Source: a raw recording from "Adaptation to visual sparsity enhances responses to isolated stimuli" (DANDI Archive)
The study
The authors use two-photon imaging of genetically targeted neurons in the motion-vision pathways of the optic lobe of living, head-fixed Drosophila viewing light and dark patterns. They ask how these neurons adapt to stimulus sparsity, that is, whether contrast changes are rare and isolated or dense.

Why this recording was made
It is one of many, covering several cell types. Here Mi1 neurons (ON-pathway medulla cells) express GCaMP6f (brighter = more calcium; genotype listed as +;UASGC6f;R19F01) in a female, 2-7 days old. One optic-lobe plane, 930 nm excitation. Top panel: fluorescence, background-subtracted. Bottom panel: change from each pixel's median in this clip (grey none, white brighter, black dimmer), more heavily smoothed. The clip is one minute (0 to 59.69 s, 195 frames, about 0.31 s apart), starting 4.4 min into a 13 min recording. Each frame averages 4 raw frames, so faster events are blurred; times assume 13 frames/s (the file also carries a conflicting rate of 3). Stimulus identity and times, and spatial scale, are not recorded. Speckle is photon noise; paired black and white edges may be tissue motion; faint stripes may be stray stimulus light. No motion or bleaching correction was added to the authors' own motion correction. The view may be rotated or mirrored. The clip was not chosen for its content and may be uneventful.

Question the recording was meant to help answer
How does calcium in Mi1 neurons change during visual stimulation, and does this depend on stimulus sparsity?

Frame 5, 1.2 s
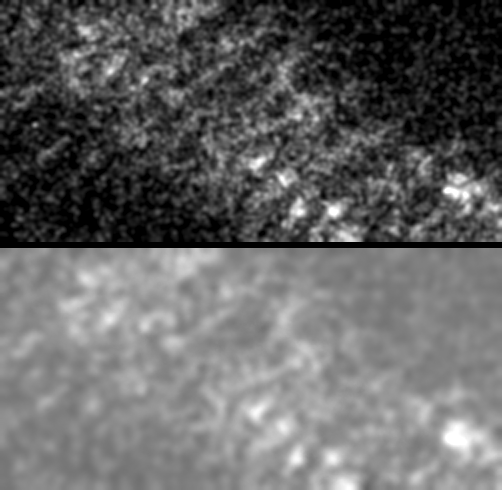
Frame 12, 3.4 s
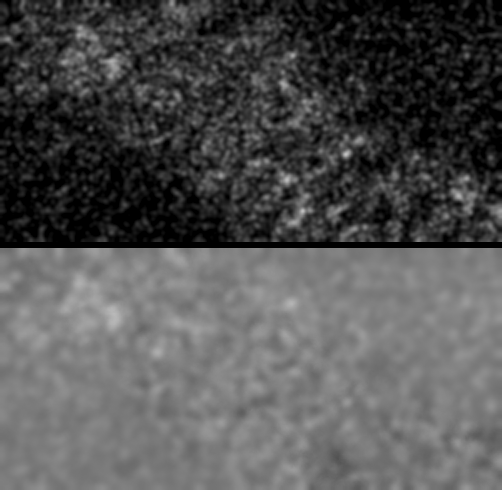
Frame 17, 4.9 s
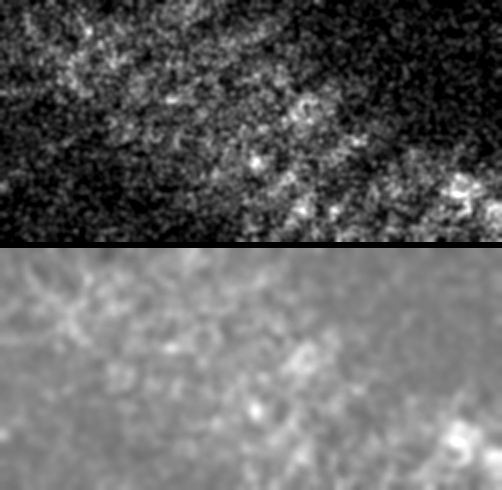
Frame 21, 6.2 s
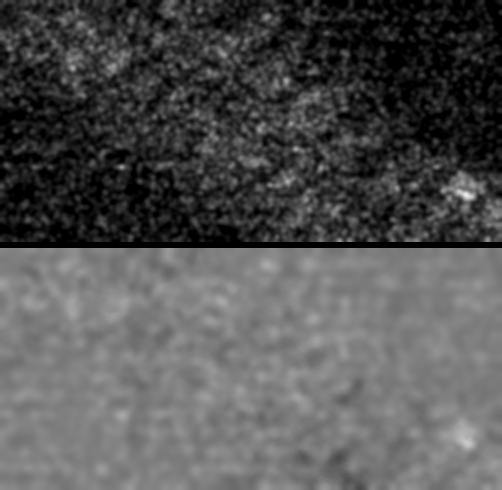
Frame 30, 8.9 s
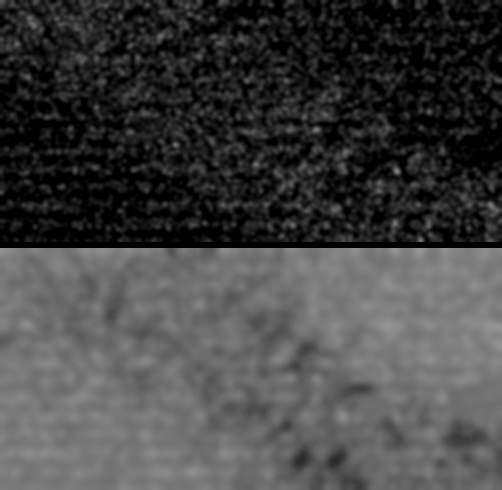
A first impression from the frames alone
Mi1 response onsets may sit on a hidden clock of about five frames (about 1.6 s) with skipped beats. The onsets read from the frames and notes are near frames 5, 15, 31, 56, 62, 67 and 72 for broad responses, and 145, 150, 155 and 160 for late, mostly local ones. All lie within about one frame of multiples of roughly 5.2 frames counted from the first. The switch to broad stray-light bands near frame 83 and the local rise near frame 134 also fall close to this grid. Note 8 saw no fixed rhythm, but it had only three onsets. A display that updates at a fixed step and often presents nothing would produce this, and it would recover the missing stimulus timing: each response could be sorted by the number of empty steps before it. An intrinsic rhythm is less likely because beats are skipped and different columns take part. The fit is post hoc, frames are coarse, and the edge-site event at frame 178 does not fit well.

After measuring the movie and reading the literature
Five-frame response clock not established after measuring onsets
Responses of fly visual neurons that seemed to fall on a hidden 1.6-second beat show at most a weak tendency to do so once start times are measured, and responses the first reader had not listed fall on the beat no more often than chance.

Mi1 cells in the fly's ON pathway brighten many times in this minute, and the first reader proposed that the onsets share a hidden beat of about five frames (1.6 s). The test that counts most is whether events left off the list also keep the beat. They do not: 7 of 15 lie within one frame of it, where chance gives 5.8. The tests that would settle the matter, the unaveraged 13-minute trace and the stimulus log, could not be run.

The brightenings are real. The Mi1 belt rises 1.7- to 5-fold at frames 31, 56, 62, 67 and 72, and single columns light up later. The reader's eleven numbers all fit the grid, but some are not onsets: 145 is the peak of a rise from 139, and the event at 15 is a slow climb. Measured half-rise times of the same events give no significant beat with a free period (p=0.25).

Some evidence leans the other way. Ten of the eleven measured events still fit within one frame of a fitted grid (p=0.048 against jitter, 0.30 against random runs with similar gaps). A grid fitted to the early events predicts three of four late ones (p=0.04 and 0.13). One of six regions favours the 5.0-5.4 band (p=0.004 uncorrected), as do belt onsets at the lowest of four thresholds (p=0.023). A loose clock is therefore not excluded; the test loses power once onsets scatter by 0.8 frame.

Averaging and excerpting matter. Each frame pools four raw frames, so 0.31 s sampling and the indicator's decay confine rapid successive events to gaps of several frames, and one minute in thirteen gives few events. Together with picking from selected stills, this could produce the pattern.

Two of five sister movies show a regular train: seven responses at 6.6-frame intervals, with matching steps in the darkest pixels. None of the five shows 5.2 frames, though their stimuli are unknown too. In this clip the stray-light stripes change at about frames 19/20, 82/83 and 131/132. That these mark stimulus blocks is inference. A small dark-pixel rise at five onsets mostly follows belt brightness, so it is not an independent stimulus marker.

The record has no stimulus log, and the source paper was not found. The nearest paper opened, PMC10522332, is a methods comparison only. A clip-wide clock is not established; a display step remains possible and would describe the protocol rather than the neurons.

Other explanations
(1) A display with a fixed step near 1.6 s and empty steps, in part or all of the clip (about 20%). FOR: 10 of 11 measured events within one frame, three of four late events predicted, edge site. AGAINST: 7 of 15 unlisted events; early gaps 6.2, 4.4, 5.9 are much less regular than the sister flash train, whose gaps scatter by about 0.2 frame; no separate stray-light step at five onsets: dark pixels rise 0.50 units (p=0.001), but only 0.15 after removing what follows belt brightness (p=0.24). Small local stimuli might leave none.
(2) Intrinsic rhythm (about 2%). AGAINST: no clear 5-frame peak in within-block autocorrelations and none in sister Mi1 movies.
(3) Motion, bleaching or splices as the cause (about 3%). AGAINST: belt-wide or column-shaped rises that return to baseline.

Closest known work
PMC10522332 (opened, Methods passages), nearest opened paper: fly visual imaging at 930 nm and 6-13 Hz with projected stimuli; behavioural rigs updated at 180 or 120 Hz with grey interleaves typically of 5 s. Same: a similar kind of set-up. Differs: it studies turning behaviour and imaging of direction-selective neurons, and the passages read report no 1.6 s step; it says filters kept stimulus light out of images. 
PMC8371135 (not opened, abstract only): contrast responses of fly OFF-pathway interneurons; its abstract mentions no clock.
What is left as new: nothing established.

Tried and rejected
Not possible here: the raw unaveraged 13 frames/s trace, the full 13 minutes, and the stimulus log. These are the tests that would settle the claim.
Whole-trace autocorrelation: no peak near 5 frames, weak humps near 14-15 and 27; within blocks, none clear at 5.
Stripe amplitude as a marker of single events: correlation with belt -0.04 to 0.18; at five onsets 181 vs 166, p=0.05.
Early or late events alone, free period: p=0.26-0.74.
Six regions: five give pre-set-band p=0.10-0.80 and one, the edge site, 0.004.
Adding 178, or 83, 134 and 178, to the list lowers R from 0.95 to about 0.80, though the list stays significant in the pre-set band (p=0.0015 and 0.0005).
With a free period, other periods reach p<0.05 in sister movies (6.79, 3.55 and 6.5 frames), so single small p values here deserve caution.

